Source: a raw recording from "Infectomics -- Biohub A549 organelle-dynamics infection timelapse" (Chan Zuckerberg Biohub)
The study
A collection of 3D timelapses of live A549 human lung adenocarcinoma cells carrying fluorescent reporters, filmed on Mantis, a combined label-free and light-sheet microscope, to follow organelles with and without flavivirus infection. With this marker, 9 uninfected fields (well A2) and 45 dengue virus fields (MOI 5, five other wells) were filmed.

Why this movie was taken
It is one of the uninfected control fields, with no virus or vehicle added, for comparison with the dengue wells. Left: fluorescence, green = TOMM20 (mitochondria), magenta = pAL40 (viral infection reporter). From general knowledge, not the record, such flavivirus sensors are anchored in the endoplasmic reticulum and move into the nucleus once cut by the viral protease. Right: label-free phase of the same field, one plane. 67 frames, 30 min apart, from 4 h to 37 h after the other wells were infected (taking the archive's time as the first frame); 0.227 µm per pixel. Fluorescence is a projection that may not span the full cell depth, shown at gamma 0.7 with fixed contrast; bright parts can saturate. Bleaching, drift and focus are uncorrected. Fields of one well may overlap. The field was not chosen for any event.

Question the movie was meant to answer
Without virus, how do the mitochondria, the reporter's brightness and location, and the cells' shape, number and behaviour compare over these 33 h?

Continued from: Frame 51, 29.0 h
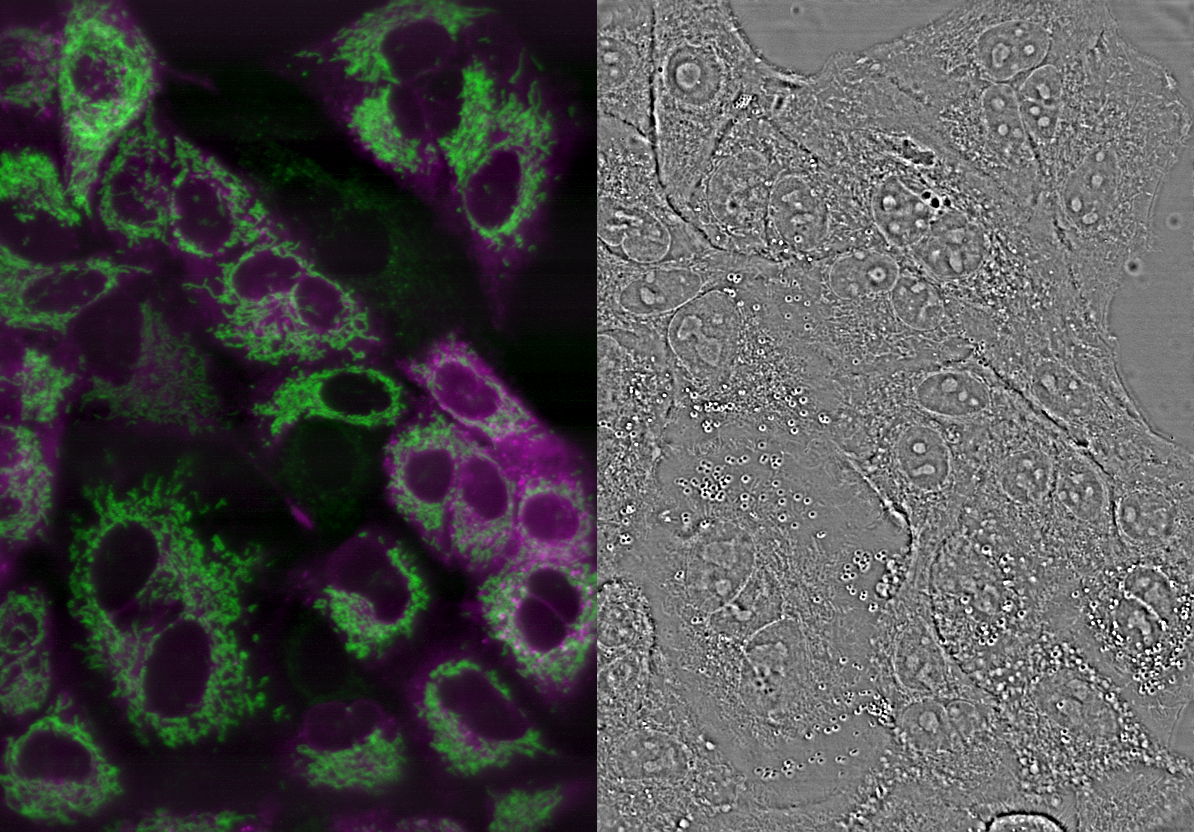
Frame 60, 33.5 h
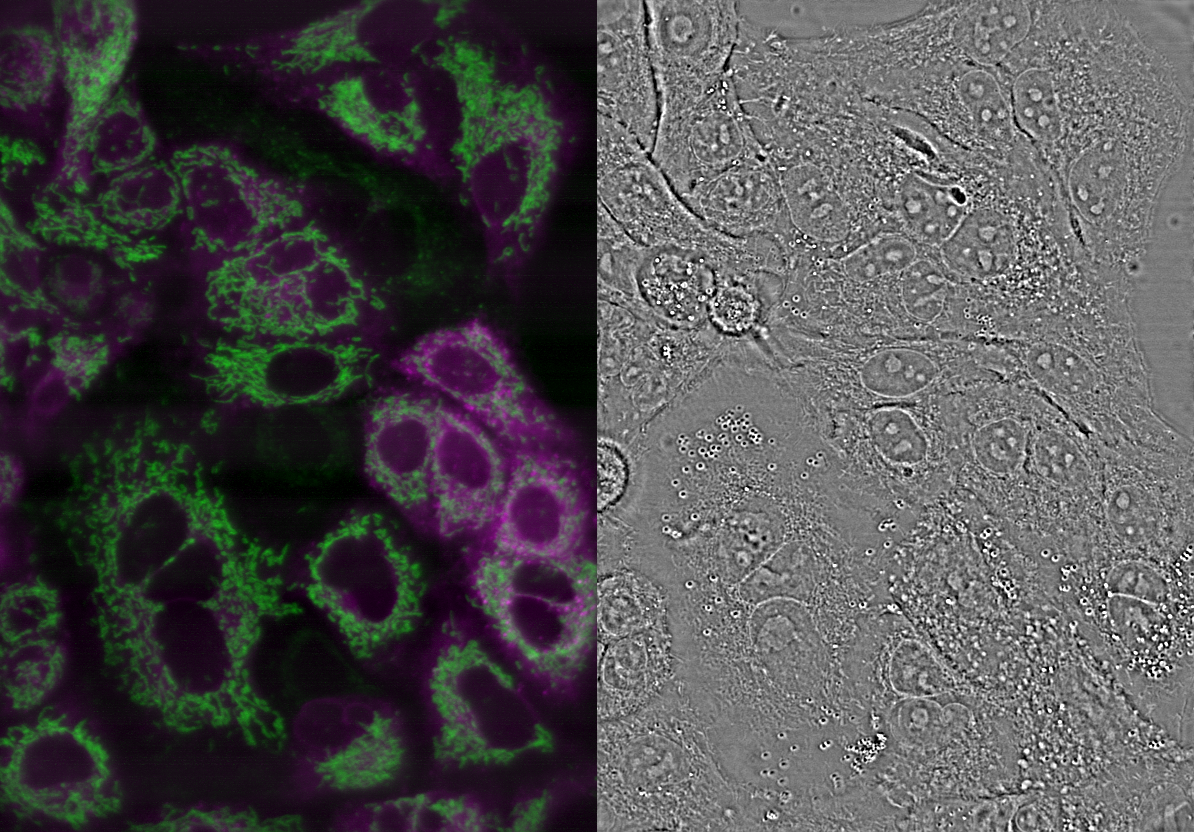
At least three cells divide and a fourth rounds, so proliferation continues as the patch crowds. At the left-hand margin a cell rounds at 31 h with mitochondria scattered through it, and by 31.5 h two bodies lie there, each with mitochondria and reporter, probably daughters although the field cuts one off.

In the upper left of the patch, one of the second division's daughters divides again. It rounds by 32 h, is two cells by 32.5 h and flattens by 33 h with mitochondria-ringed nuclei. Its own birth was at 6.5 to 7 h, so this cell cycle took about 25.5 h; its sister has not yet rounded.

The central granule-rich cell follows. Its weak mitochondrial network still surrounds a large nucleus at 32 h; it draws in at 32.5 h, leaving a long retraction fibre, is a ball at 33 h and probably two daughters at 33.5 h, both weakly TOMM20-labelled. The reporter across one daughter's centre resembles that in earlier compact daughters, so it is not convincing evidence of cleavage. Many large granules stay in the flat sheet below, so those probably belong to the fused cell.

That fused, intensely TOMM20-labelled cell again shows three nuclei, confirming that the third was only hidden. The sixth-division pair stays joined. A further cell at the left margin is a ball at 33.5 h.

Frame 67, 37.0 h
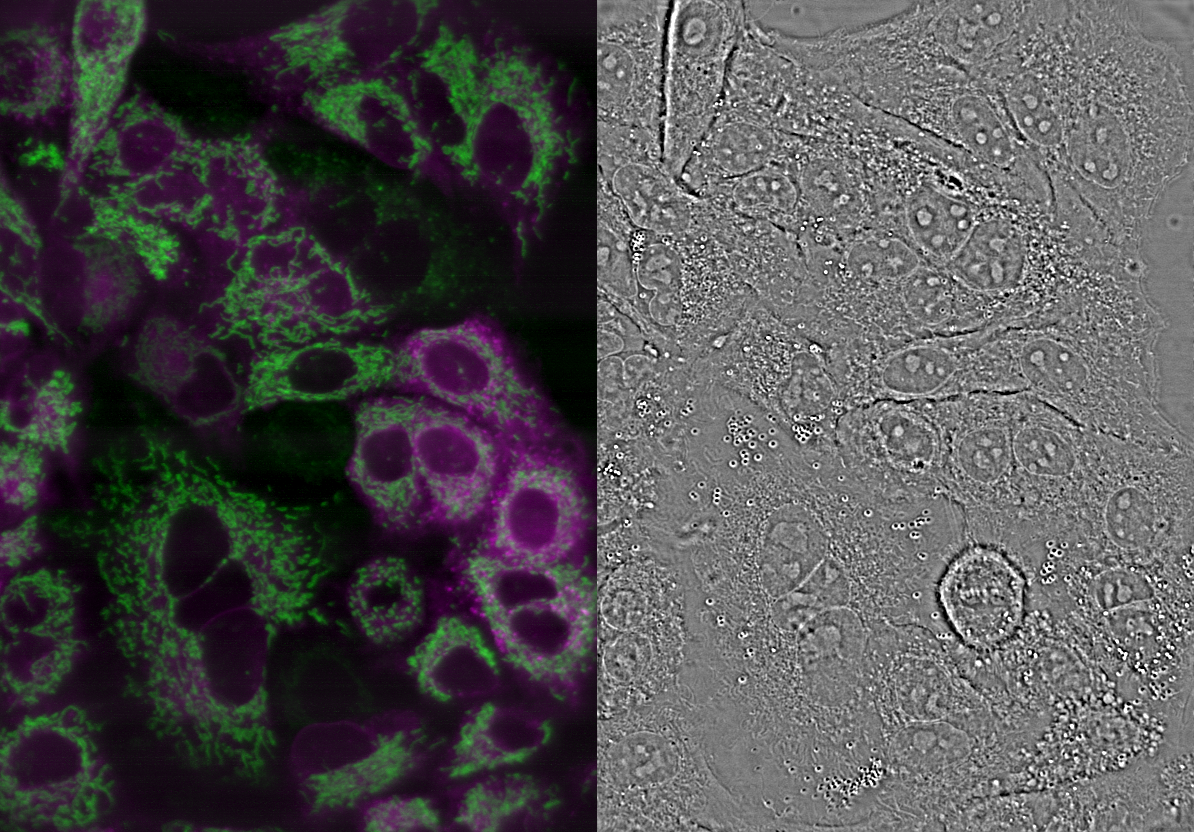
Division continues to the end of the movie. The ball at the left-hand margin divides by 34 h into two bodies, one blebbing strongly, each with mitochondria and reporter; by 34.5 h both have re-spread, so the blebbing was not death. Below the strongly reporter-labelled group, one cell rounds by 35 h with mitochondria around a small dark centre, is two daughters by 35.5 h, and these flatten with reporter-poor nuclei by 37 h. Its neighbour, beside the intensely TOMM20-labelled cell, follows: mitochondria cover its nuclear region by 36.5 h, and by 37 h it is a ball. A bar across its middle in phase, within the mitochondrial ring, is probably a metaphase plate, so this cell is caught just before chromosome separation.

The central granule-rich cell's division is now secure. Both daughters spread, and by 35 h reporter and mitochondria sit beside dark nuclei, probably near the centrosome, so the earlier central signal was not cleavage.

The fused, intensely TOMM20-labelled cell keeps three nuclei and has not divided in the 31 h since it formed. Over 33 h, the uninfected cells keep dividing and rearranging their mitochondria, without convincing sustained nuclear reporter gain.

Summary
This uninfected A549 patch keeps growing, migrating and remodelling for 33 h. Twelve divisions are seen: six between about 5 and 13 h, one at 22.5 to 23.5 h and five between 31 and 35.5 h, two of these partly cut off at the left margin. A thirteenth cell is in probable metaphase at 37 h. Dividing cells round within about half an hour to an hour, mitochondria pass to both daughters, and most re-spread about an hour later. One second-division daughter divides again about 25.5 h after its birth.

Between 5 and 6 h a binucleate, intensely TOMM20-labelled cell apparently fuses with a single-nucleus neighbour. The resulting trinucleate cell evens out its TOMM20 by 12.5 h, enlarges its mitochondrial territory and does not divide.

Mitochondria stay largely filamentous but shift between one-sided masses, perinuclear rings and columns, probably through transport along microtubules and cell movement. Edge cells ruffle, spread and retract, probably through actomyosin; smooth, cell-free-looking area falls from about a fifth of the field to about 3%. The reporter stays mainly around nuclei and is strongest in the right-hand group.

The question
The movie answers this partly. Location is the clearest result: nuclei show no convincing sustained reporter gain. In the right-hand group nuclear signal stays near half that of the surrounding cytoplasm from 9 to 37 h, and near 0.6 in the sixth-division pair from 13 to 34 h. In one dengue field, by contrast, many nuclei become far brighter than their cytoplasm. Rounding and overlying cytoplasm briefly put signal over the cell centre, so compact cells are poor evidence of cleavage.

Mitochondria change position more than form (8, 13, 20 and 37 h). Cell number rises, but migration, fusion and the field edge prevent a net count. TOMM20 falls to about 40% of its starting brightness. Another control field does the same (40%) and a dengue field nearly so (45%), so this is mostly bleaching, focus or dilution rather than infection; the 10.5 h dimming was an imaging effect.

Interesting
1. A trinucleate cell probably forms by spontaneous fusion. Two separate cells (4.5 h) bridge by 5 h; bright mitochondria flank the neighbour's nucleus by 6 h, its reporter mass scatters, and three nuclei share one network by 7 h. TOMM20 evens out about 7 h later, near the fast end of the 7-24 h reported after induced fusion (PMC2912852). I am fairly confident of fusion, not of its trigger or of cell-cycle arrest. Multinucleate cells in dengue wells therefore need not be caused by virus. A membrane dye, mixed cells of two colours, p21 and EdU would test this.

2. The sixth division's daughters, linked by a probable bridge at 13 h, rejoin by 16 h and remain joined. The bridge may have regressed, giving a binucleate cell, or sisters may simply have re-adhered. A photoactivated cytoplasmic dye would show whether contents mix. The nearly unlabelled paired nuclei in the upper patch deserve the same test.

3. Divisions bunch early and late, with only one seen between 13 and 31 h. With a cycle near 25 h, the late wave could partly be early daughters dividing again, as one cell did. Another field of the same well shows several divisions between 14 and 23 h, so well-wide synchrony is unlikely and chance in a small field is enough. Mitotic counts across all nine control fields and a FUCCI reporter would tell.

